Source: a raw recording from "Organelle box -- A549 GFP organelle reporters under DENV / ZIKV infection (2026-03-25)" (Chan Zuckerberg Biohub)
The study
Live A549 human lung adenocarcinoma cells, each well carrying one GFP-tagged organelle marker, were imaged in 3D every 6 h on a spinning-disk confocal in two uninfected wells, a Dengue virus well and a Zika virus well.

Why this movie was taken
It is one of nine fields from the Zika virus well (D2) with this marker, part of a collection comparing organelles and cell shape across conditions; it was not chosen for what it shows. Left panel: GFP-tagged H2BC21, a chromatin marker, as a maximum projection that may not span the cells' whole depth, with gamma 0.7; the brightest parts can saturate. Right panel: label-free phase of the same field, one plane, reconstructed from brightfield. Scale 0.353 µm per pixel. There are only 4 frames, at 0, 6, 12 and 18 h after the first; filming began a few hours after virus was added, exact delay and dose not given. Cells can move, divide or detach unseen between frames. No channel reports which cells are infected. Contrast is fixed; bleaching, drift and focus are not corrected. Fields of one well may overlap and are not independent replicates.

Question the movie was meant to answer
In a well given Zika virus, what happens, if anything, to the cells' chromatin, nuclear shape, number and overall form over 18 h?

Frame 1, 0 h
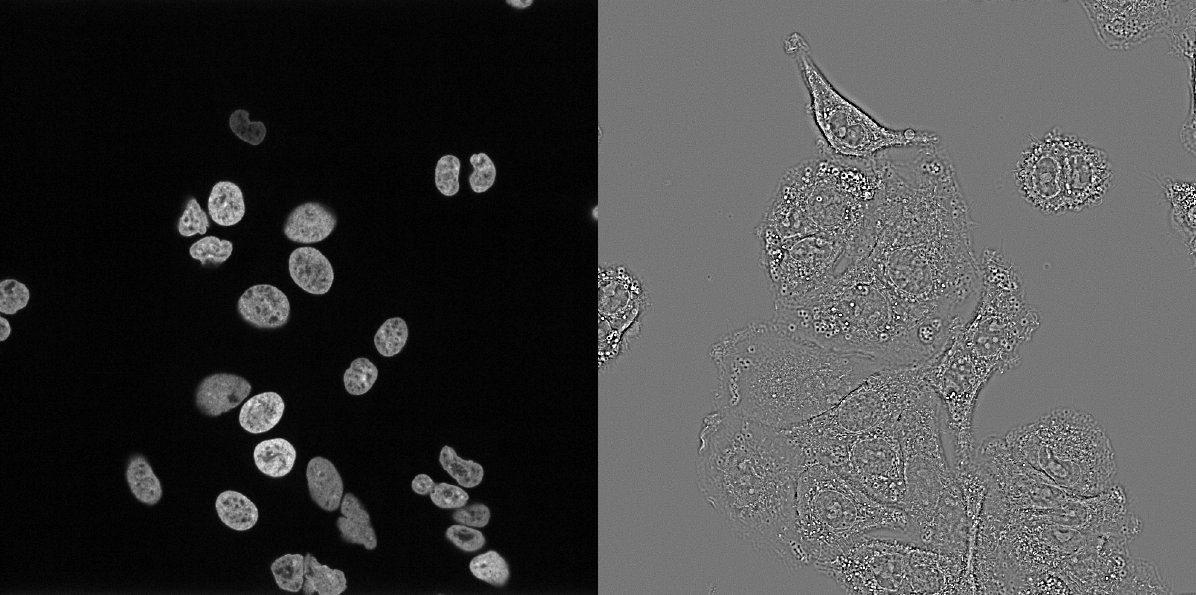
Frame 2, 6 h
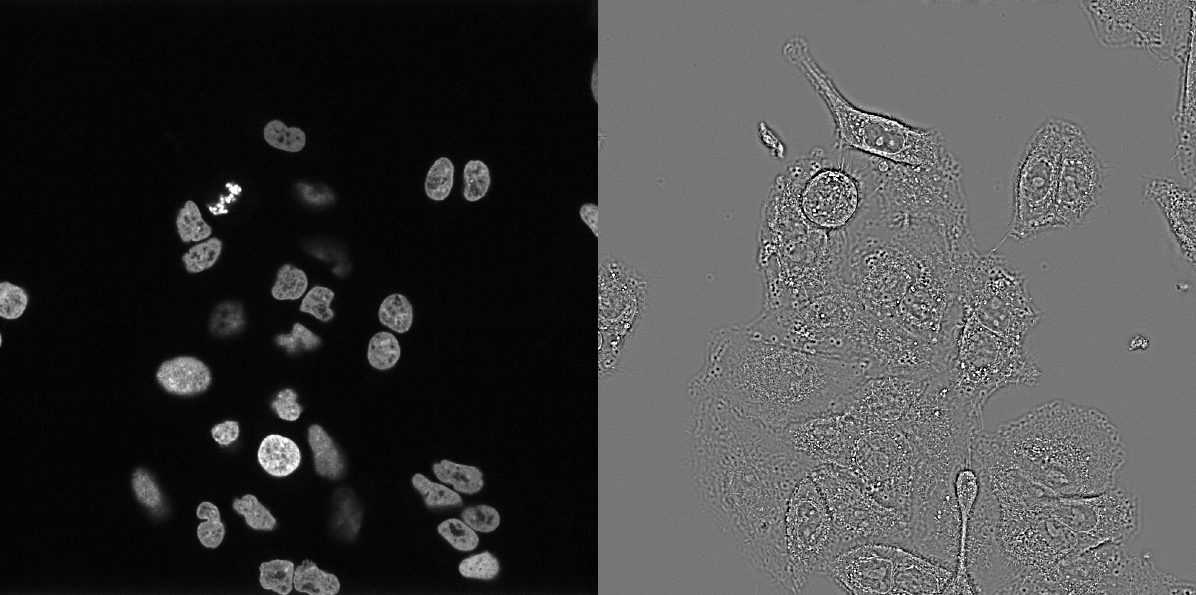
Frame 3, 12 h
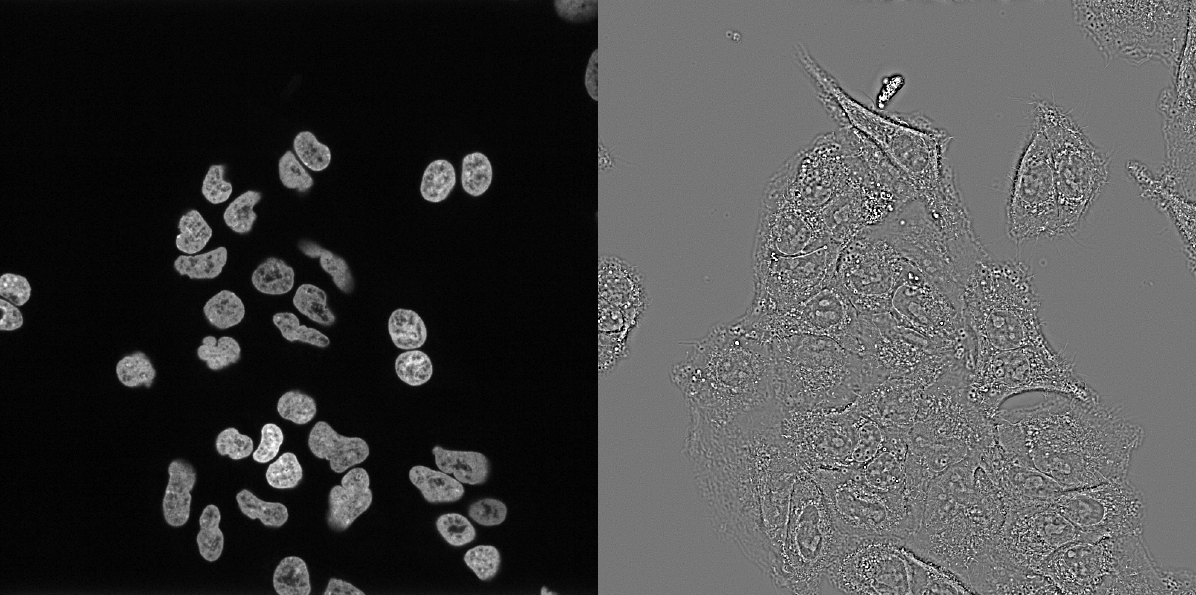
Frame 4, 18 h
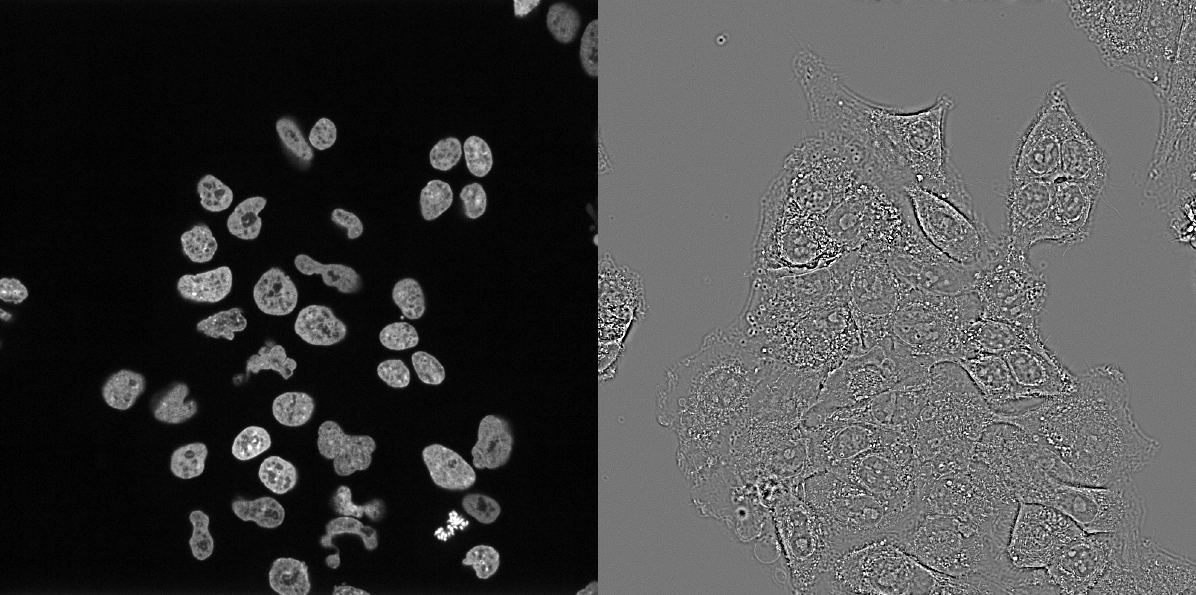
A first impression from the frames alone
Newly appeared notched nuclei take two paths: some round up, others stay cleft or worsen. Seen: two notched nuclei of the upper centre at 6 h lie where one round and one still elongated nucleus sit at 12 h, and at 18 h large, smooth nuclei occupy that place. Nearby, a cloverleaf nucleus at 12 h lies where a jagged, multilobed nucleus with a detached-looking chromatin body lies at 18 h. Inference: notching soon after division may be a reassembly shape that growth of the nucleus normally relaxes, and a subset fails to relax. A single-frame count of irregular nuclei would then mix recent birth with lasting damage, which matters for any infected versus uninfected comparison. Lineages over 6 h gaps are provisional.

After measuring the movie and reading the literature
Notched nuclei sometimes smooth out, newborn or not
In a lung-cancer cell line, about four in ten notched nuclei looked smooth six hours later, with no clear difference between newly divided cells (6 of 14) and others (14 of 33), and the same happened without virus; the counts are too small to say whether recent division causes the notches.

The test this claim needs, frequent imaging of nuclear shape against time since mitosis with a lamina marker, cannot be run on four frames six hours apart. What follows is a coarse substitute, and it does not decide the matter.

What is seen. In the upper centre, two nuclei at 6 h (solidity 0.965 and 0.932, so one clearly notched) are followed by large smooth ones at 18 h (0.975 and 0.966). Their GFP content fits recent birth. The jagged 18 h nucleus with a satellite body is real and in focus. Its claimed origin, the cloverleaf, is doubtful: phase texture favours a bilobed nucleus beside a granular cluster, although the automatic linker sided with the reader. The best case is one pair from a metaphase at 6 h: both notched at 12 h, one smooth and one still cleft at 18 h.

What was counted, over six movies. Notched newborn nuclei became smooth in 6 of 14 cases and notched non-newborn nuclei in 14 of 33. Thus recovery is not seen to be special to newborns, but the intervals are wide (21-67% and 27-59%). At the 0.95 cut-off newborns are not clearly more notched (17 of 56 versus 50 of 189). Against that, severe notching is commoner in newborns (12 of 56 versus 21 of 189, p=0.07), more so with uncurated divisions (20 of 75), and smaller nuclei are more irregular under one segmentation but not another. A contribution of recent mitosis is therefore open. Movies also differ strongly, from 0 of 5 to 4 of 5.

Virus is not needed: uninfected fields hold 105 of 287 irregular nuclei and the two Zika fields 62 of 227, and notched nuclei recovered in every other movie opened. One well and no infection marker rule out any claim about a viral effect.

Could the imaging make it? In part. The maximum projection may not span the nucleus, so tilt, height or focus could hide or create a cleft and change area. Blurred nuclei were excluded from counts, but tilt cannot be. Six-hour gaps allow wrong links.

Mechanism is untested. Crowding gave mixed results: solidity rises with distance to the nearest nucleus (rho 0.30), but not steadily with local density.

The nearest paper opened, PMC13650492, shows nuclear wrinkles in uninfected MCF10A cells that are reversible at low density and persist at high density. What remains here is a further instance in A549. The caution that a single snapshot mixes passing and lasting shapes stands; its link to recent birth is unproven.

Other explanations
1. Notches left by mitosis that growth relaxes (the first reader's reading), about 30%. For: the rounding nuclei, the one metaphase-anchored pair, the newborn excess at the 0.93 cut-off (12 of 56 versus 21 of 189, p=0.07) and the area trend. Against: no excess recovery (6 of 14 versus 14 of 33) and little newborn excess at 0.95 (p=0.61). Low power; notching that resolves within a few hours is invisible here.
2. Mis-linked lineages, projection or focus explain the apparent paths, about 15%. For: the reader's cloverleaf-to-jagged link is disputed, the linker and phase disagree, 6 h neighbours are out of focus, several links need manual correction. Against: the metaphase-anchored pair is in focus at 12 and 18 h.
3. Virus damage in a subset, about 5%. For: a Zika well; newborn notched nuclei recovered in 3 of 10 in the two Zika fields versus 3 of 4 uninfected (one field), too few to compare. Against: irregular nuclei are not rarer in uninfected fields (105 of 287, 37%) than in the two Zika fields (62 of 227, 27%); Dengue 38 of 104. No infection readout, one well per virus.

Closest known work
Nearest: PMC13650492 (passages opened). Nuclear wrinkles in MCF10A, live lamin B1 imaging: transient and reversible at low density as neighbours approach, persistent at high density. Same: reversible and persistent shapes in uninfected cells. Differs: cell line, lamina label, wrinkles rather than outline notches. Left as new here: only that outline notches in A549 with GFP-H2BC21 also come and go.
PMC13761373 (passages opened): nuclear blebs typically form within 12 h after mitosis; some reabsorb, others last to mitosis (about 50/50 in MEFs). Same: two fates, post-mitotic timing. Differs: blebs forming in interphase.
PMC4350100 (passages opened): YB-1 knockdown gives lobulated G1 nuclei through faulty envelope reassembly. Same: mitotic origin. Differs: needs a perturbation; relaxation not followed in passages read.
PMC11647624 (passages opened): vimentin at nuclear concavities in MDA-MB-231; vimentin loss largely prevents TGF-beta dysmorphia in A549. Differs: no age dependence in passages read.
PMC10308086 and PMC8730821 (passages opened): excess lamina area stored as folds that vanish on spreading; PMC10308086 describes rounded shapes just after mitosis and deformation later.

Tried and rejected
Merging-based segmentation fused touching nuclei and was dropped; under it the area-solidity trend vanished in uninfected (rho 0.05) and reversed in Dengue (-0.15) fields, so that trend depends on segmentation. Of 50 proposed divisions, 30 were kept by eye, plus three pairs in the main movie added by hand. The additions matter: without them newborns below 0.95 are 13 of 50, and recovery is 4 of 11. The earlier non-newborn group (331 nuclei; 21 of 52 recovering) could hold missed divisions, so it was replaced by a stricter one. Per movie, newborns below 0.95 range from 0 of 5 to 4 of 5 (main 7 of 20, Zika 5 of 16, uninfected 1 of 8, 4 of 5, 0 of 5, Dengue 0 of 2), so pooling hides large differences; p values treat nuclei as independent, which they are not. Solidity detects visible positives (jagged 0.81-0.84, smooth 0.97-0.98).

